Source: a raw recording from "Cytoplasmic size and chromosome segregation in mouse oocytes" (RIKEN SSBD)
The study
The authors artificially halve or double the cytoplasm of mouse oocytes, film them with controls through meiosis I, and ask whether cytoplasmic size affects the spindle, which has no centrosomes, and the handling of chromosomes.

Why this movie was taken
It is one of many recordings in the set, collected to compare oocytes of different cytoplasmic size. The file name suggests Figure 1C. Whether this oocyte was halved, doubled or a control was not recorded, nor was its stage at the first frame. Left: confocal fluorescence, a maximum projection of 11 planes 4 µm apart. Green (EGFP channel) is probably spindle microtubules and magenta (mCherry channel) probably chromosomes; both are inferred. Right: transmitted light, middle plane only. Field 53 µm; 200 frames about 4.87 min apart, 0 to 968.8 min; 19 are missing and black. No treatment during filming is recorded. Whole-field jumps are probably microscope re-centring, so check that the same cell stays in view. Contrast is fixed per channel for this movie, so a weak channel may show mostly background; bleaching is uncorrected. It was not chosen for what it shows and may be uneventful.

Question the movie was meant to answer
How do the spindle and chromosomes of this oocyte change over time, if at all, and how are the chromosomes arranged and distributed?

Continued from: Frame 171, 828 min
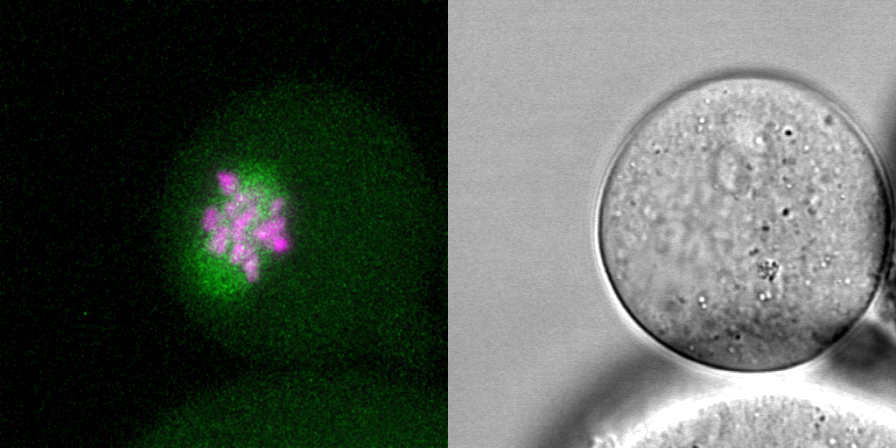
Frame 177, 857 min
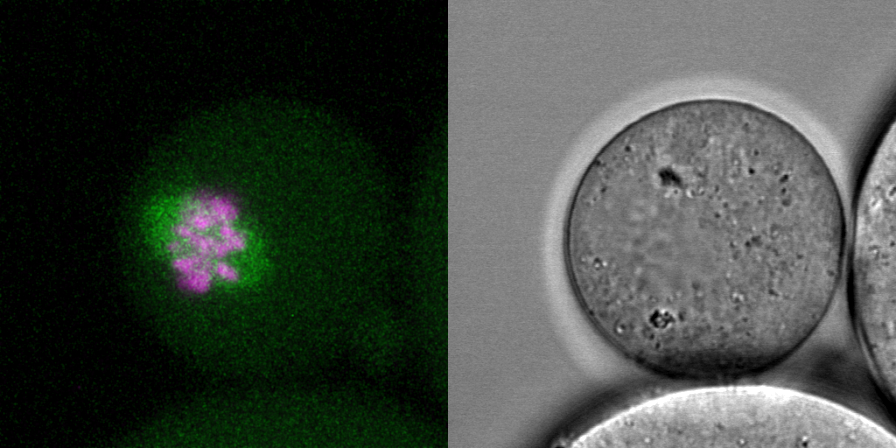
The polar body continues to hold its metaphase II-like state, three and a half hours after its chromosomes first aligned, and its whole spindle turns again. The axis swings toward the viewer until, at 842 min, no poles show beside the chromosomes. Separate condensed bodies then form a nearly round disc about 12-13 µm across, with microtubule signal between them. This fits chromosomes spaced across a plate, each probably with its own fibres. Some 16-18 bodies can be told apart at 842-847 min, compatible with one complete set of 20 if a few touch, but overlap prevents a reliable count.

By 852 min two poles reappear on opposite sides, and at 857 min the plate is a tilted band about 8 µm deep. No far-poleward chromosome emerges, weakening the concern at 828 min, although one small body sits slightly toward a pole.

A granule cluster moves about 9 µm relative to the cell outline, favouring whole-cell rotation, although focus also shifts. The spindle stays about 6 µm off-centre in projection, with no anaphase or furrow, consistent with a sustained arrest.

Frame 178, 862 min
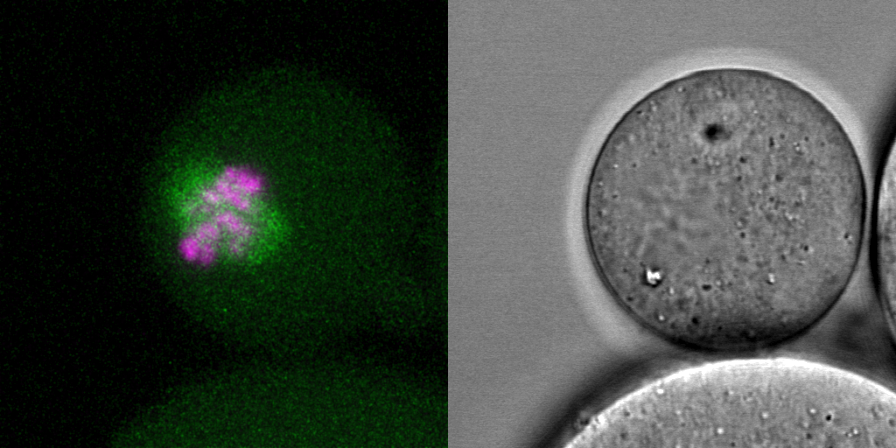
The polar body is still holding its metaphase II-like state, and its plate has turned further edge-on. The band narrows in depth from about 8 to 5-6 µm while staying 12-13 µm across. Microtubules still flank it on both sides, out to poles that remain broad and poorly focused. A pale gap divides the chromatin, but neither part has moved toward a pole, so this is more likely spacing within the plate, or a hollow centre seen obliquely, than sisters parting.

Two granule clusters on opposite sides of the spindle both turn about 20° in the same sense around the cell centre, and the plate turns by a similar angle. That is the clearest evidence yet that the cell rotates as a unit, carrying its spindle, rather than motors swinging the spindle alone. Both clusters also change focus, fitting some out-of-plane roll. The spindle stays about 6 µm off-centre.

The brightest chromatin still lies at the plate's two ends, with none far poleward.

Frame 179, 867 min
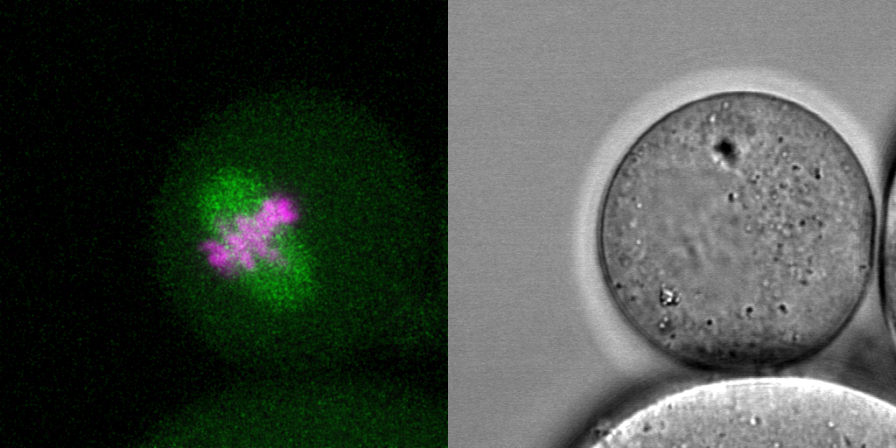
The polar body is still holding its metaphase II-like state, and its spindle now shows in clearer side view. The pale gap seen at 862 min has closed, leaving one continuous chromatin band about 12 µm across and roughly 5 µm deep. This supports spacing within the plate, not sisters parting. Two better-defined microtubule-rich halves flank the band and end in broad, blunt poles about 19 µm apart, an outline common for spindles without centrosomes.

The spindle and plate turn another 15-20° together, but both large granule clusters move less than 1 µm relative to the cell outline. In-plane turning of the whole cell therefore does not explain this step, so the 862 min conclusion should not be extended to every turn. Out-of-plane roll remains likely, because granules change focus and the poles sharpen, but the spindle may also turn within the cytoplasm.

The brightest chromosomes remain at the plate's two ends, beyond most of the microtubule signal. No anaphase or furrow is visible.

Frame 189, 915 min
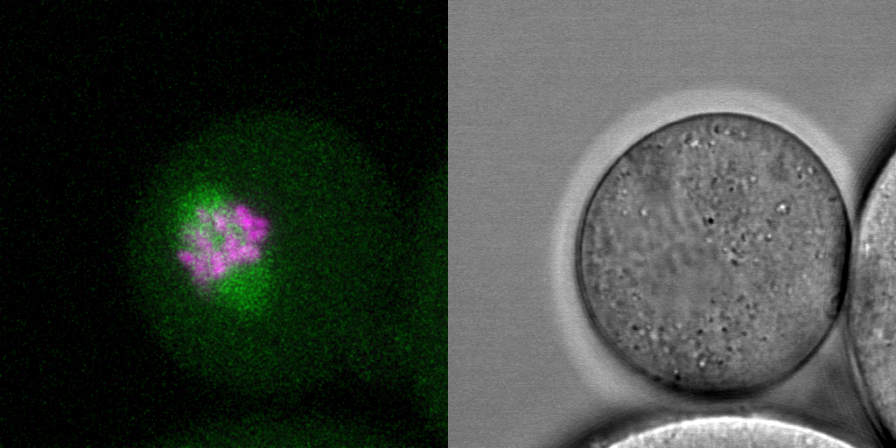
The polar body is still holding its metaphase II-like state, about four and a half hours after its chromosomes first aligned, with the plate intact. At 876 min the spindle lies almost flat in the imaging plane and gives a good reference: two blunt microtubule halves, about 19 µm from pole to pole, flank a chromatin band 12 µm across and only about 5 µm deep.

By 901-906 min the chromosomes open into separate rods and dots over about 9 µm of depth, while the poles draw to about 15 µm apart. A tilt of roughly 35° would explain both, so this does not require the spindle to shrink or sisters to part. The plate is still oblique at 915 min.

Chromatin does extend a few micrometres toward one pole at 876 min and, at 886 min, a separate chromosome lies poleward on the opposite side. Because these views are nearly edge-on, tilt is a weaker explanation, and incomplete attachment or oscillation is likelier; later overlap hides their fate.

Large granule clusters enter and leave focus, suggesting out-of-plane roll, but independent spindle tilting remains possible. The spindle stays about 5 µm off-centre, without a furrow.

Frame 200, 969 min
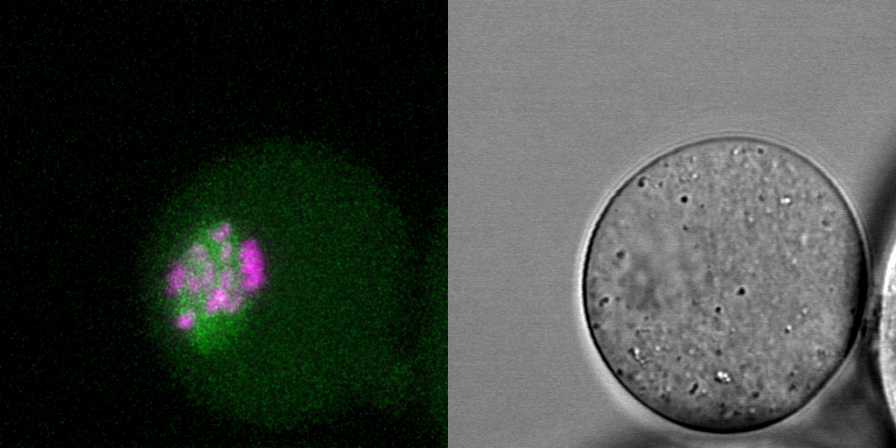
The polar body ends the recording still in its metaphase II-like state, more than five hours after its chromosomes first aligned, with sisters together and no furrow. From 925 to 949 min its spindle points nearly along the line of sight, and the plate becomes a rosette about 12 µm across. Rod-like chromosomes radiate from the rim, others lie inside, and microtubules fill the gaps. This is the arrangement expected when kinetochores are held within the spindle while arms splay outward. The rosette resolves into some 17-19 separate bodies at 925-944 min, close to the 20 expected if one or more pairs touch.

By 959-969 min the axis tilts back and one broad pole reappears. One chromosome now sits toward that pole and a bright clump marks the opposite edge; in this oblique view neither establishes misalignment. The spindle lies roughly 7 µm off-centre, slightly more than before, but rolling could cause this as easily as cortical migration.

The plate's recovery through repeated turning supports a stable arrest, probably cytostatic. Bipolarity clearly persists in this small cell, but the exact chromosome number, and hence segregation accuracy, remains unresolved.

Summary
A mouse oocyte supplies its own spindle from microtubules organized around chromosomes, without centrosomes. Here the oocyte began in late prophase arrest: its nucleus was still intact at 15 min and gone by 19 min. Bivalents condensed, an elongated spindle formed around them by about 63 min, and most congressed by 204 min. The plate kept loosening and regathering for hours, probably through attachment correction. Homologues parted between 477 and 482 min and were about 18 µm apart at 501 min. A protrusion rose from the cortex by 487 min, after anaphase had begun; the cell turned and bulged strongly before the furrow gathered the central spindle, and the microtubule bridge was gone by 574 min.

The products were unequal, about 34 and 52-59 µm wide. Both kept condensed chromosomes and were building new spindles by 589 min, forming bands by 647 min. The larger product's chromosomes then left view. The polar body held a metaphase II-like plate to 969 min, through repeated turning, without visible sister separation.

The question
The movie answers this partly. The meiosis I spindle became bipolar and stayed about 23-26 µm long through most of metaphase while bivalents formed a recurrent but uneven plate (83-477 min). Homologues then separated into two compact sets (482-501 min), with a few trailing pieces at 482 min and no visible laggard at 501 min. Each product received chromosomes and assembled a spindle (589-647 min). The polar body's chromosomes appear as a band or disc depending on tilt (for example 828, 876 and 969 min), with one or two at times a few micrometres poleward (706-716, 769 and 876-886 min).

Face-on, the polar body's plate resolves into about 16-19 bodies, compatible with a set of 20 given overlap, so segregation accuracy remains unknown. The undivided oocyte was about 60 µm wide and the products' combined volume is similar, which tentatively suggests a halved oocyte. Another oocyte of the set (L27), with a more gently curved outline, carried a 30-40 µm spindle, but neither treatment is recorded, so no size effect can be inferred.

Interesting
1. The polar body assembled and held a meiosis II spindle for over five hours. Its cytoplasm may retain enough Cdk1, Emi2 and tubulin for an egg-like arrest. I am confident of the spindle, less so of the cause. Large size may not be needed for condensed chromosomes to persist: polar bodies about 26-27 µm wide in two other recordings also kept them amid microtubules, in one without a clear plate. Test with a Cdk1 activity sensor, Emi2 depletion and parthenogenetic activation.

2. The polar body holds roughly a fifth of the combined volume. The chromosomes were off-centre from the start, 12-20 µm from the cortex in projection, and neared it from about 18 to 12 µm between 453 and 482 min. In other mouse oocytes, actin-driven spindle movement and protrusion after anaphase onset keep polar bodies small (PMC6168559). Here a protrusion formed, so a spindle long relative to the cell may have left the furrow deep. This is a guess; depth is not tracked. Test by whole-cell 3D imaging in oocytes of graded size, with actin or formin-2 perturbation.

3. A lobe rounded up around the oocyte's homologue set at 521 min and merged back by 536 min, before division finished, while the probable polar body lay out of focus over the cell. Chromatin, through Ran, or the central spindle may locally trigger actomyosin contraction. I am unsure, because rotation could mimic it. Test with myosin and membrane reporters in 3D, plus Ran inhibition.

